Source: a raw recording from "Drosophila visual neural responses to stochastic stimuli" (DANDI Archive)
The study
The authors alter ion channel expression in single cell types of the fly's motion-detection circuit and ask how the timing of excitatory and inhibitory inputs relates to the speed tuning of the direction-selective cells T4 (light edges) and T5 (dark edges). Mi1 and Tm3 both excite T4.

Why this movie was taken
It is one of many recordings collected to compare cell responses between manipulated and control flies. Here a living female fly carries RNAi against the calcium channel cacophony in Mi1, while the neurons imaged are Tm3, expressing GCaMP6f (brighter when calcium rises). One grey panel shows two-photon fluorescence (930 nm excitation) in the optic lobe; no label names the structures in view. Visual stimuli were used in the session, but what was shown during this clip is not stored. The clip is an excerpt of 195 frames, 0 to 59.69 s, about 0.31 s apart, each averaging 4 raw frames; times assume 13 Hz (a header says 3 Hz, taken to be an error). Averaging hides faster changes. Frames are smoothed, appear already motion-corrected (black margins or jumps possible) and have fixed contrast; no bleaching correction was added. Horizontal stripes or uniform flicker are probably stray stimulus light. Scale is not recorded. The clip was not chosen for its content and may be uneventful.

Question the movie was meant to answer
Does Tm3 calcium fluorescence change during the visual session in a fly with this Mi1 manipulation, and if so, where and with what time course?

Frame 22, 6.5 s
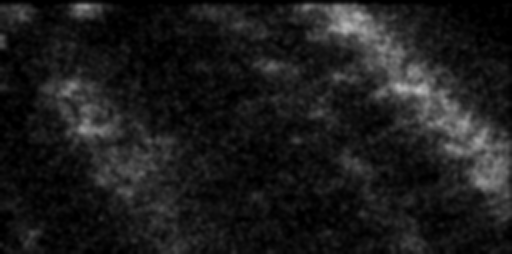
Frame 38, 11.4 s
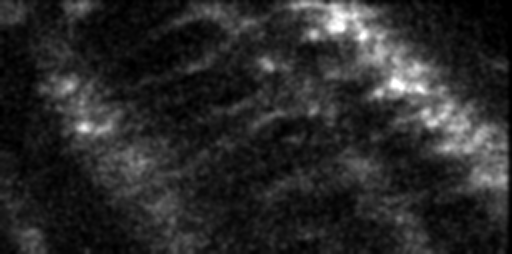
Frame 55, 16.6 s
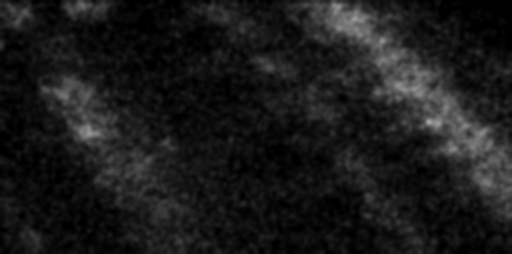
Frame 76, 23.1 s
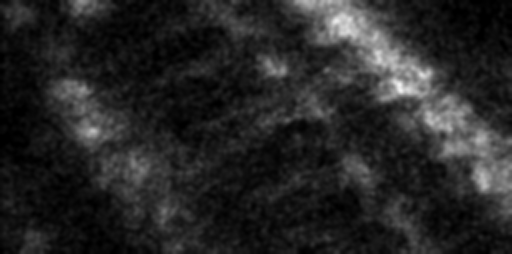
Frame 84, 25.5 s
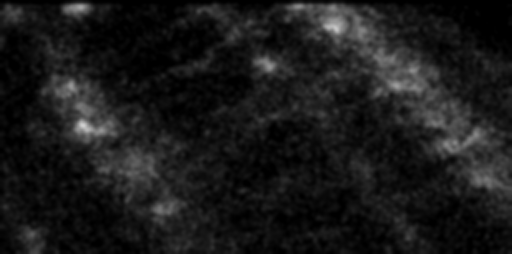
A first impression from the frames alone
The probable output layer brightens just before the plateau ends, without a matching rise in the probable input layer. Seen: late peaks at about 5.2, 26.5, 36.6, 46.2 and 56.6 s, in five of six cycles, while the opposite layer stays level or has begun to fall. At 56.6 s many of the same neurites and knots are in view as at 55.7 s, which weakens a pure refocusing account; at 36.6 s the arbor changes shape, which supports one. Inference: calcium entry or presynaptic input confined to the terminals late in the stimulus, a second stimulus phase, or tilt locked to the stimulus. If neural, Tm3 output calcium would not simply copy dendritic calcium, which matters for T4 input timing.

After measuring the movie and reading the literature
Deep Tm3 layers flash as each response ends
In two flies the deep branches of a motion-pathway neuron brighten briefly near the end of most or all six visual response cycles while the shallow branches do not, but the effect is statistically weak in the first fly and the cause is untested.

What counts against the finding comes first. In this movie the late peak is not significant when only unfiltered samples inside the plateaus are used (p=0.20, n=6), and one of six cycles lacks it. The fold test behind my earlier p<0.001 was biased by plateau edges, with 53% false positives in simulation, and is withdrawn. No calcium-insensitive marker and no stimulus log exist, so focus and cause cannot be tested directly.

Tm3 arborises in M1, M5 and M9/10 and contacts T4 (established). Of three labelled layers, the left is probably M1, the thin middle one M5 and the bright right one M9/10, judged from soma-like spots on the left and fibres beyond the right (inferred).

What is seen: aligned to the fall of the left layer, the right layer reaches 1.28±0.06 of its plateau median two frames earlier, with the left at 1.01±0.03, and it is the brightest plateau frame in 5 of 6 cycles. The first reader's account needs two corrections. The middle layer rises with it (1.24±0.07), and the rise is graded along the layer, 1.03 to 1.42.

The stronger case is a second fly of the same genotype, 1 of 5 other movies opened. There the late output maximum exceeds all earlier plateau samples in 6 of 6 cycles, at 1.46 of the preceding level with the input at 0.88. It is significant edge-free if the plateau end follows the output (p<0.001), but not with the input-fitted end, whose window stops before most of the peak. So there the deep transient comes when the M1 response is already ending. Neither control shows it, but their stimuli are unknown and one has no usable M1; two other movies could not be tested.

Focus explains part: comparing frames of similar pattern cuts the main-movie rise from about 1.4x to 1.2x, and leaves 1.19-1.66x in the second fly. Somata change little. I put a neural origin at about 70%.

Why does M1 stay quiet? Pairing arbors along lines parallel to the visible neurites, the deep layer exceeds M1 in 6 of 6 cycles in each fly (main 1.04-1.17 vs 0.91-0.92; second fly 1.39-1.64 vs 0.84-0.88). This weakens the view that different columns are in view, though part of the contrast is M1 falling and cells were not traced. A difference between arbors of the same cells is possible (0.33), not shown.

Could the processing create it? Averaging four frames blurs timing to 0.31 s and can mix movement into a frame; it would not by itself favour deep layers at one phase. The 60 s excerpt samples one unknown stimulus, so no wider claim is made than two flies. The source paper was unreadable; the nearest opened paper is PMC13211874.

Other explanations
1. Focus or tilt locked to the stimulus (20-30% as main cause). For: matching frames cuts the main-movie rise from about 1.4x to 1.2x; gain is graded across the field; the brain oscillates laterally near 0.93 Hz in and out of plateaus; right-layer pattern predicts the layer ratio weakly to moderately (cross-validated r 0.37 on, 0.31 between plateaus; 0.66 for late frames, though it predicts a low mean there). Against: second fly after matching, steady somata, calcium-like decay, CV between plateaus half that during them (0.10 vs 0.21). A z-shift during the stimulus cannot be excluded without a marker.
2. Last of several ordinary peaks within each plateau (about 30%, compatible with a neural origin). For: several output peaks per plateau and the edge-free p=0.20 in main. Against: second fly, where it stands clear of the rest.
3. Sampling: M1 and deep arbors in view belong to different cells or positions (about 30%). For: the rise covers only part of the output layer, and lines of slope +10 in the second fly give no difference (0.95 vs 0.92, 4/6 cycles). Against: slopes -40 to -10, which fit the visible neurites, keep it in 6/6 cycles.
4. Early fall of the input layer and not a rise of the output: part of the contrast (input 0.94 main, 0.88 second fly), but not the output rise itself.
5. Stray stimulus light (<5%): dark region nearly constant.
6. Effect of the Mi1 knockdown: cannot tell.

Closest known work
Nearest opened: PMC13211874 (keyword passages), C2 and C3 calcium recorded in several medulla layers during flashes. Same: one columnar cell type compared across layers. Differs: other cells; larger amplitude in M1, similar kinetics across layers; no end-of-stimulus transient in the passages read. Left as new: a deep-layer-only transient at the end of the response in Tm3, if it is neural and from the same cells.
PMC13643278 (opened, passages): uneven ion channels between dendrite and axon in T4/T5; a possible substrate, no Tm3 calcium in the passages.
PMC7655108 (opened, passages): receptor and channel localisation in T4/T5; anatomy.
PMC5435463 (opened, passages): Mi1 and Tm3 supply most T4 synapses; anatomy.
PMC7485980 (opened, passages): serotonin and lamina cells; not a match.
From memory only: Yang et al. 2016 (Cell), subcellular voltage and calcium imaging including, as I recall, Tm3 by layer. I tried PMC5606228, which is not in the open collection, so id and content are unchecked. If as recalled, layer-dependent Tm3 calcium is already known in kind.

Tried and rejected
Folded high-pass test: withdrawn for edge bias; with it go its p values, including a nominal p=0.014 in the middle layer of control rec_15982188, which the edge-free test does not support (p=0.94), and p=0.005 for the main input layer. Regular ~1 Hz train in intensity: no dominant line. Lateral shift as cause: correlation with fast output intensity 0.05. Output-layer-only rise: rejected. Uniform event along the layer: rejected. Pattern regression as focus test: inconclusive. Travelling wave: not seen in the second fly. Boxcar end in rec_15982457 differs by about 0.9 s between input and output fits, so there the output peak comes at or after the end of the input response, and 'just before the plateau ends' holds for the output trace only. Mismatched columns as the favoured reason: weakened by a check. Two automatic neurite-orientation estimates: unreliable.

